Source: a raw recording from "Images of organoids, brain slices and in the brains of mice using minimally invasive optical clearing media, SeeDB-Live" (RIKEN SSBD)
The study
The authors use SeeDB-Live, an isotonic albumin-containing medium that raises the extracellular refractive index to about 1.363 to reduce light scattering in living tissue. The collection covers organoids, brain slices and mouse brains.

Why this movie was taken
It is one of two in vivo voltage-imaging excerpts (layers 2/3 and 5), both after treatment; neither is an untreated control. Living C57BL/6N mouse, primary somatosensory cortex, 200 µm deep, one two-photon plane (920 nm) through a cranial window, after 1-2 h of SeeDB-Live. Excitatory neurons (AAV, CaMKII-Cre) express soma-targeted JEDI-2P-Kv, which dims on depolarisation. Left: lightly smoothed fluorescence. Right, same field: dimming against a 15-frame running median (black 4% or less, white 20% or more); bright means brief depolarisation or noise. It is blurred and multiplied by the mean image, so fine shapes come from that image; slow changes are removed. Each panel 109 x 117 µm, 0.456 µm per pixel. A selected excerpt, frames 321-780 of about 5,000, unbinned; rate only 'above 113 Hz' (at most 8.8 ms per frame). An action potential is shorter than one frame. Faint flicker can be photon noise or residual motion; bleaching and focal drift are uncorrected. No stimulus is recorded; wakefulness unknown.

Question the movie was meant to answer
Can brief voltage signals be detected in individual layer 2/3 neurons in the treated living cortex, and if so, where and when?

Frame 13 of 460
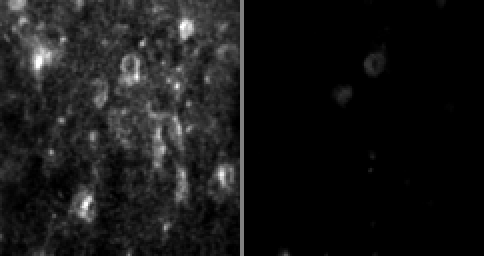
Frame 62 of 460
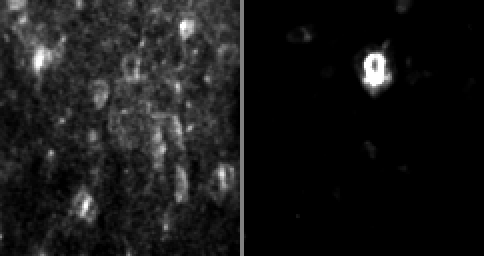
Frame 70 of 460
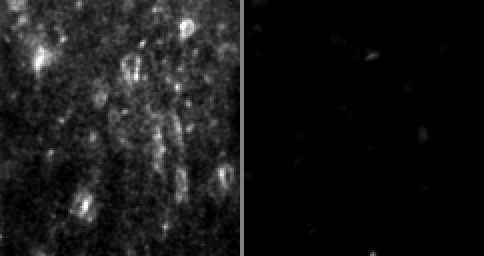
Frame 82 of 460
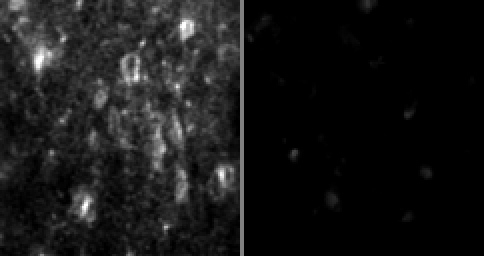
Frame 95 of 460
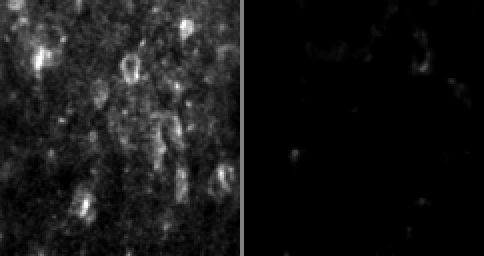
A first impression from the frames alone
Strong dips are too uniformly deep for randomly sampled 1-2 ms spikes. Seen: the narrow neuron's seven strong dips are all about 19-33%, and the ringed neuron's eight about 16-27%, with few intermediate dips (94, 287, and 252-253 in the narrow cell). Established from the notes' cited recordings: the sensor recovers from a spike in about 1-2 ms, while the frame lasts up to 8.8 ms. Inference: the scan crosses each soma in only a small part of a frame, so single spikes at random times should often be caught partway down or missed, giving a broad spread of depths. Mostly deep dips suggest depolarisation that fills more of the frame: short bursts, a broad afterdepolarisation, or slower sensor decay here. Noise and threshold hide dips below roughly 6-8%, so part of the gap could be selection.

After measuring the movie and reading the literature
Neuron voltage dips linger into the next frame
In two mouse cortical neurons, the brief dimming that marks electrical activity had on average not fully gone one video frame (at most 9 ms) later, which a very fast single spike alone does not explain; why it lingers is untested.

First, what speaks against a simple answer: no single-spike model I tried reproduces how deep the narrow cell's dips are (26% seen, 17-19% predicted, P 0.001-0.009), and the recordings that would settle the cause, kilohertz or patch, do not exist here.

The sensor dims when a neuron depolarises, and published single-spike responses are over within a millisecond or two. The microscope visits each soma once per frame, up to 8.8 ms apart, for about 1 ms (inferred from its 15-18 scan rows). The first reader argued that short spikes should then give a broad spread of depths.

The dips are real: 10 in the ringed cell, 7 in the narrow one. But a spike that misses the soma's scan leaves nothing to count, so detected dips cluster near full depth even for fast spikes. In the ringed cell the spread is ordinary (P 0.21-0.28). In the narrow cell it is unusually tight (P 0.003-0.006), yet a 3-5 ms decay does not explain that better, and counting a shallow event at 252-253 weakens it to P about 0.1. So the depth argument fails in one of two cells and is fragile in the other.

Different evidence supports some lengthening. The frame after a dip is dimmer in 16 of 17 events (median baseline), by about 3% and 5%. Only 5 of 17 stand out singly, but no one event carries the mean. Image shift is unchanged and six of seven silent regions are flat at those frames. Another baseline gives a larger value but also 1.2-1.7% before the dip. Dips are also flatter across the soma than a 1 ms decay allows.

A 1 ms spike with a 1.2 ms sensor is 20 log units worse than a somewhat slower spike and sensor with a small tail, which fits the ringed cell well. Bursts of one or two spikes with a slow sensor are 5.8 units worse jointly, yet come nearest to the narrow cell's depth, so bursts remain open. Cooling of the window and after-depolarisation are ordinary causes, and frame interval trades off against both.

No projection or time binning was applied. The light spatial smoothing flattens rows slightly. The excerpt was chosen for brief signals, which may favour deep events, but should not dim the following frame. The display black level may scale depths.

The source passages I read report detection, not duration. The nearest work, PMC13082015, already treats undersampled JEDI-2P-Kv spikes. Layer 5 repeats this only weakly. The lingering is seen in two cells; its cause, and any link to clearing, is untested.

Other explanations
1. Bursts or doublets (first reader), about 25%, more for the narrow cell. For: 1-2 spikes with a slow sensor (2 ms spike, 2.9 ms sensor) passes every ring summary and comes closest to the narrow depth (21 vs 26%, P 0.040). Against: still 5.8 log units below the best joint model; 1-3 spikes with a 2 ms sensor -7.9; fast-sensor bursts -14. Fast-sensor bursts predict pre-dip dimming of 0.13-0.14 of depth (0.03 seen; P only 0.11 and 0.15, so weak) and steeper soma profiles (P 0.045, 0.001). Tight doublets with a fast sensor leave almost no next-frame residual. Bursts are therefore not excluded.
2. Fast 1 ms spike with nominal sensor: about 3%. Explains ring depth spread, but not the next-frame dimming (P 0.001 in each cell) nor narrow depth (P 0.001).
3. Plateau of 3-7 ms: about 10%. 7.5-14 log units worse at 8.8 ms per frame, but 2.5-11.5 at 6 ms.
4. Artefact (smoothing, motion, neuropil, baseline): about 7%. Against: noise frame-to-frame correlation -0.04, no shift, silent cells flat except 1 of 7. The mean baseline does add about 1.5%.
5. Small numbers for narrow-cell uniformity: plausible; 7 events, one of two cells, weakened by including 252-253.

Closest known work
Nearest: PMC13082015 (FORCE1s preprint; passages opened). Same: JEDI-2P-Kv isolated spikes in vivo, 27.6% with 1.0 +/- 0.3 ms off time; spike counts fall on downsampling because spikes miss the sampling window; amplitude loss and variability against sampling phase analysed. Differs: kilohertz recordings, no scan-line profiles. Left as new: only the next-frame residual and flat soma profile in 2 cells at about 113 Hz.
Others opened in part: PMC10570354 (JEDI-1P temperature kinetics); PMC13441978 (FACED 2.0, JEDI-2P-Kv spikes about 20%, 800 vs 400 Hz); PMC13577304 (JEDI3, spike waveforms); PMC6707784 (objective cools brain 2-3 C); PMC8157065 (after-depolarisation in layer 2/3 prefrontal slices); PMC11178882 (JEDI-2P-Kv at 500-1000 Hz).

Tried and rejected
Depth uniformity as a general test of duration: rejected, since missed spikes never enter the histogram and the spread among detected dips hardly changes between 1 and 5 ms decay. Hidden shallow dips: no excess. Temporal smoothing, motion, neuropil leak: not supported. A single-spike account of the narrow cell's depth: came out against. One early script failed on a print format and was rerun. Searches for scan-timing and in vivo after-depolarisation found nothing closer; no caption from a preprint search. My first draft miscounted silent ROIs and understated the burst rival; corrected here.

